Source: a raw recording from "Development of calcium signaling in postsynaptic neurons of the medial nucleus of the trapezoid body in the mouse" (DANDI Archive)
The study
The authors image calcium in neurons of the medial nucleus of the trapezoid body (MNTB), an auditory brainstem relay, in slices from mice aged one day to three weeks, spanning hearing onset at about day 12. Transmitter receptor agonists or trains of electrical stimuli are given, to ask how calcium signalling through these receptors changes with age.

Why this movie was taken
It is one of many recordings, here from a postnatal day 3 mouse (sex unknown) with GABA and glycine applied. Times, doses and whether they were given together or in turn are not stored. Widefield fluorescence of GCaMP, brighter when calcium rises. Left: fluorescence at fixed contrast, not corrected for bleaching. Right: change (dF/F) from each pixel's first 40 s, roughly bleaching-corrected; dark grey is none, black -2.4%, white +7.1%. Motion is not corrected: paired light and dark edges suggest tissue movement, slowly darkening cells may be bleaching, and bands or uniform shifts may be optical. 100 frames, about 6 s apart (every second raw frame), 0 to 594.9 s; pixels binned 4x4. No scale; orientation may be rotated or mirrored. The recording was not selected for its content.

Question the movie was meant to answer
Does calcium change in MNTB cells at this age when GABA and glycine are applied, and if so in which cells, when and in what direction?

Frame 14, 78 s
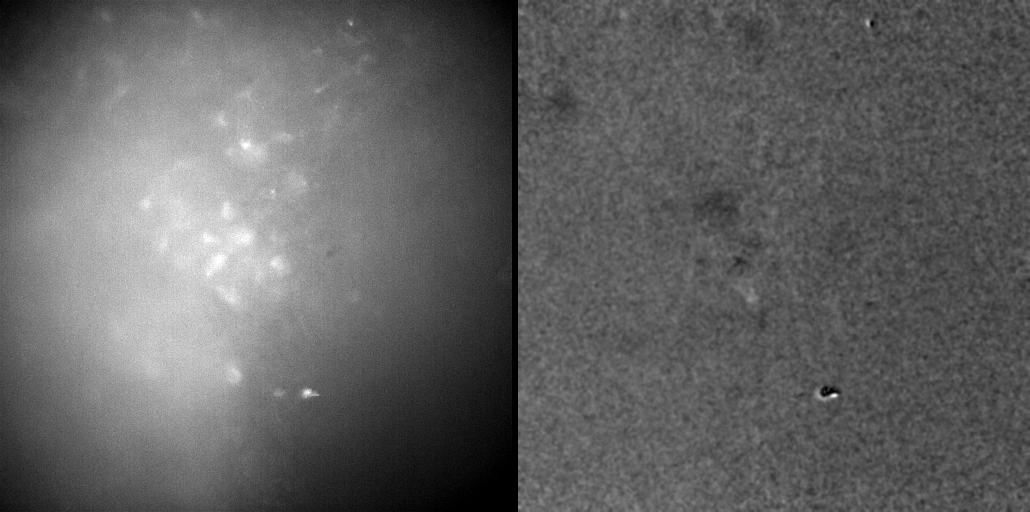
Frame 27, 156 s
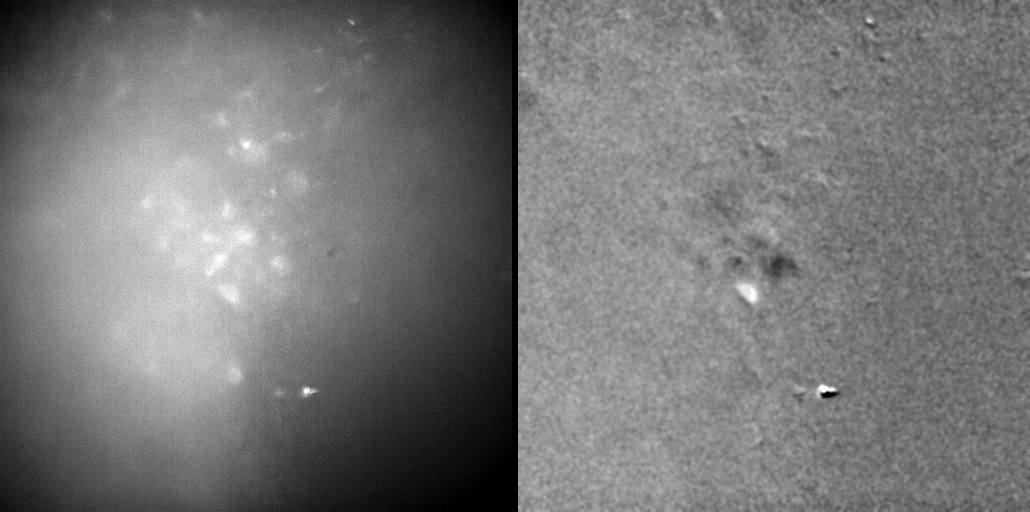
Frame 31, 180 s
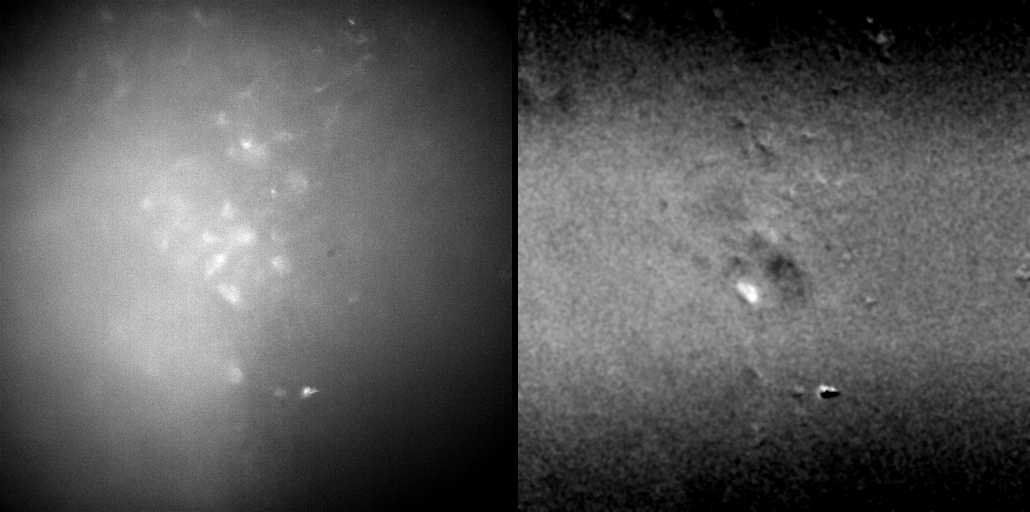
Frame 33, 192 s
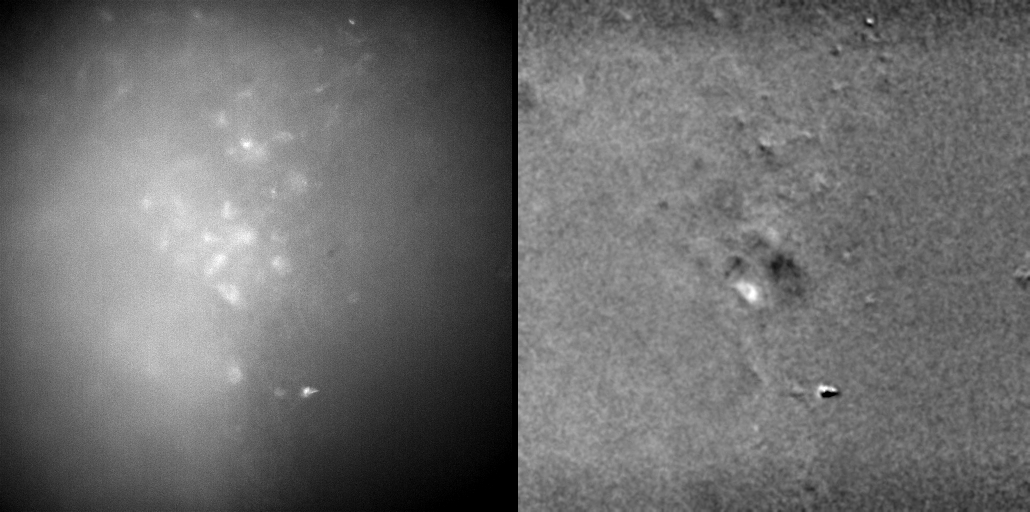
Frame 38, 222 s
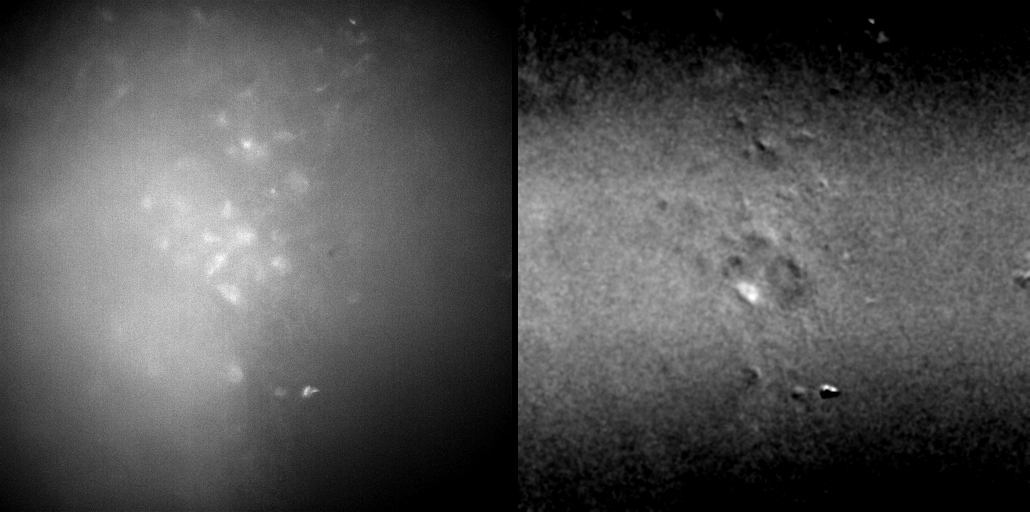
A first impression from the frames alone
Deep sources switch repeatedly between two fixed calcium-like levels. Seen: soft-edged sources, wider than an in-focus soma, fall or rise by about 1-2% of local light within one 6 s step. They hold that level for tens of seconds and return to nearly the same level, several times over. No opposite rim appears, and in-focus cells do not move at those steps. Known: bleaching is gradual and one-way, and displacement pairs loss with gain. Inference: cells below focus alternate between a sustained firing state (upper calcium level) and silence (lower level), as a bistable or plateau-firing immature cell might. Glia or an unnoticed local optical cause remain possible. Out-of-focus light dilutes the signal, so the change within the cell itself could be much larger than 1-2%.

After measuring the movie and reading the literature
Deep newborn brainstem cells flip between two levels
In a slice of newborn mouse auditory brainstem, three blurred, cell-sized spots repeatedly flip between a brighter and a dimmer level and hold each for tens of seconds to minutes, as if single neurons were switching sustained activity on and off, though the cause was not tested.

The cause of this signal is untested: there is no red channel, blocker, focal stack or electrical recording. What can be checked is whether blurred sources in this P3 slice really flip between two levels.

For 3 of the 5 sources the first reader listed, they do. A and B beside the lower-edge cell and the outlying patch E each make at least four abrupt steps of about 1-1.6% and return. Two levels beat one in both the corrected and uncorrected panels, while 0 of 200 random central sites pass the same tests. C makes a single excursion, 48 to 216 s, and loses its two-level support after detrending. D does not show held switching, and neither do F and G, which I had added. 'Fixed levels' is fair for B, less so for A, whose upper level sinks by about 1%.

The changing area in A, B and E is round and about 16 um wide, like a blurred soma. Tissue displacement explains at most 8% of any step image. A and B lie in central rows and show no opposite-sign partner above 0.46 of the step. Horizontal banding is a real concern at the margins: across all seven sources, steps coincide with band changes (p below 0.001), though not for A, B and C alone (p=0.18), and the last E steps are doubtful.

One of five other movies holds a similar source: in a P7 slice a blurred, cell-sized spot brightened for about 90 s, fell and brightened again. Four movies have no source with three or more held steps.

My reading, at about 65%, is that single GlyT2-lineage cells, mostly below focus, alternate between sustained high and low calcium. Firing and silence are inferred. Intrinsic bistability is one possible cause (about 30%); synaptic drive, injury, shading debris and the agonists remain. Step times show no synchrony (p=0.64), but A, B, C and E are all low together in four frames around 168-210 s, more than expected (p=0.015, chosen after viewing), so independence is not established and a drug effect may contribute.

The paper averages in-focus cells only, and the parts read do not describe switching. The nearest known behaviour is phasic firing in vasopressin neurons, with Purkinje cells close behind. What would be new is only the place and age. A decisive test would record green and red at the depth of these cells with cell-attached recording before any drug, then add tetrodotoxin, synaptic blockers and calcium channel blockers.

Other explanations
1. Local optical cause, e.g. loose debris shading the field (about 15%). For: soft-edged, mostly dimming, constant in percent as the field fades. Against: several sites at different times, opposite-sign partner no more than 0.46 of the step in A, B, C, and in the P7 movie the source rises above baseline with a ramp. A red-channel movie would settle it; none is available.
2. Banding, clipping or display processing. Unlikely (about 3%) for A and B (central rows, both panels, random sites 0 of 200). About 15% for E overall, higher for its last steps. Likely contributes to D.
3. Tissue motion or focus (about 3%): displacement fit explains at most 8% of step images.
4. Sensor telegraph noise (about 2%): footprints are 20-30 binned pixels wide and absent at the same central positions in two other clean movies.
5. Agonist-driven silencing, at least in part (about 20% of the cellular reading): A, B, C, E share a low period at about 168-210 s (p=0.015, post hoc) near the peak of an in-focus response; the seven-source version gave p=0.06. It does not explain steps at 48 s or after 290 s.
6. Synaptic drive, slow bursting or injury-related depolarisation instead of intrinsic bistability: not excluded.
7. Glia: made unlikely (about 5%) by GlyT2-Cre restriction and square levels.

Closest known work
Nearest: PMC3475655 (opened), vasopressin neurons alternating asynchronously between bursts of mean 85-154 s and silences of mean 16-50 s. Same: single-cell on/off states, similar durations, asynchrony. Differs: hypothalamus, electrical data and model.
PMC3527461 (opened): Purkinje cells in slices with tonic-silent or tonic-burst-silent patterns, trimodal cycles 20 s to 20 min. Differs: cerebellum, mainly model.
PMC5990604 (opened): neonatal mouse cochlear nucleus neurons fire spontaneously from P0-P1, partly intrinsically. Differs: rhythmic spiking; no minute-scale switching in the passages read.
PMC11452489 (opened): plateau depolarisations dominate calcium signals; culture, well under a second.
PMC8081840 (opened by keyword): medial superior olive before hearing, in vivo; no two-state behaviour in the passages found.
PMC10330867: the authors' paper on patterned spontaneous transmission in MNTB, not in the open collection.
Left as new: the place and age only (calcium signal in or near newborn MNTB), in three sources of one slice, with one similar episode in another.

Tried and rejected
Motion and focus: do not explain the steps. Fixed camera pattern: not at the same central positions in the other two clean 4x4-binned movies. Opposite-sign partner: not near A, B, C; not excluded for three late E steps. Banding: coincides with steps over all seven sources, so D, F and G are no longer claimed; not significant for A, B, C (p=0.18). Step synchrony: 45 against 42+/-4.7 for eight sources (p=0.28); A, B, C, E alone 5 against 5.3 (p=0.64), low power. Shared low period: p=0.06 for seven sources, p=0.015 for A, B, C, E all low, p=0.09 for at most one up, so independence is not claimed. Weak source I and the bead: not two-level by BIC. P21 candidates: banded or clipped. Constant percent step as a shadow test: uninformative.
Could processing create it? Bleach correction: no for A, B, E, seen in the uncorrected panel. 4x4 binning, smoothing and surround subtraction: 0 of 200 random sites; smoothing does widen the footprint. Keeping every second raw frame hides events under 6 s and could merge brief ones, but cannot by itself make levels hold for 11 to 27 frames as in B.

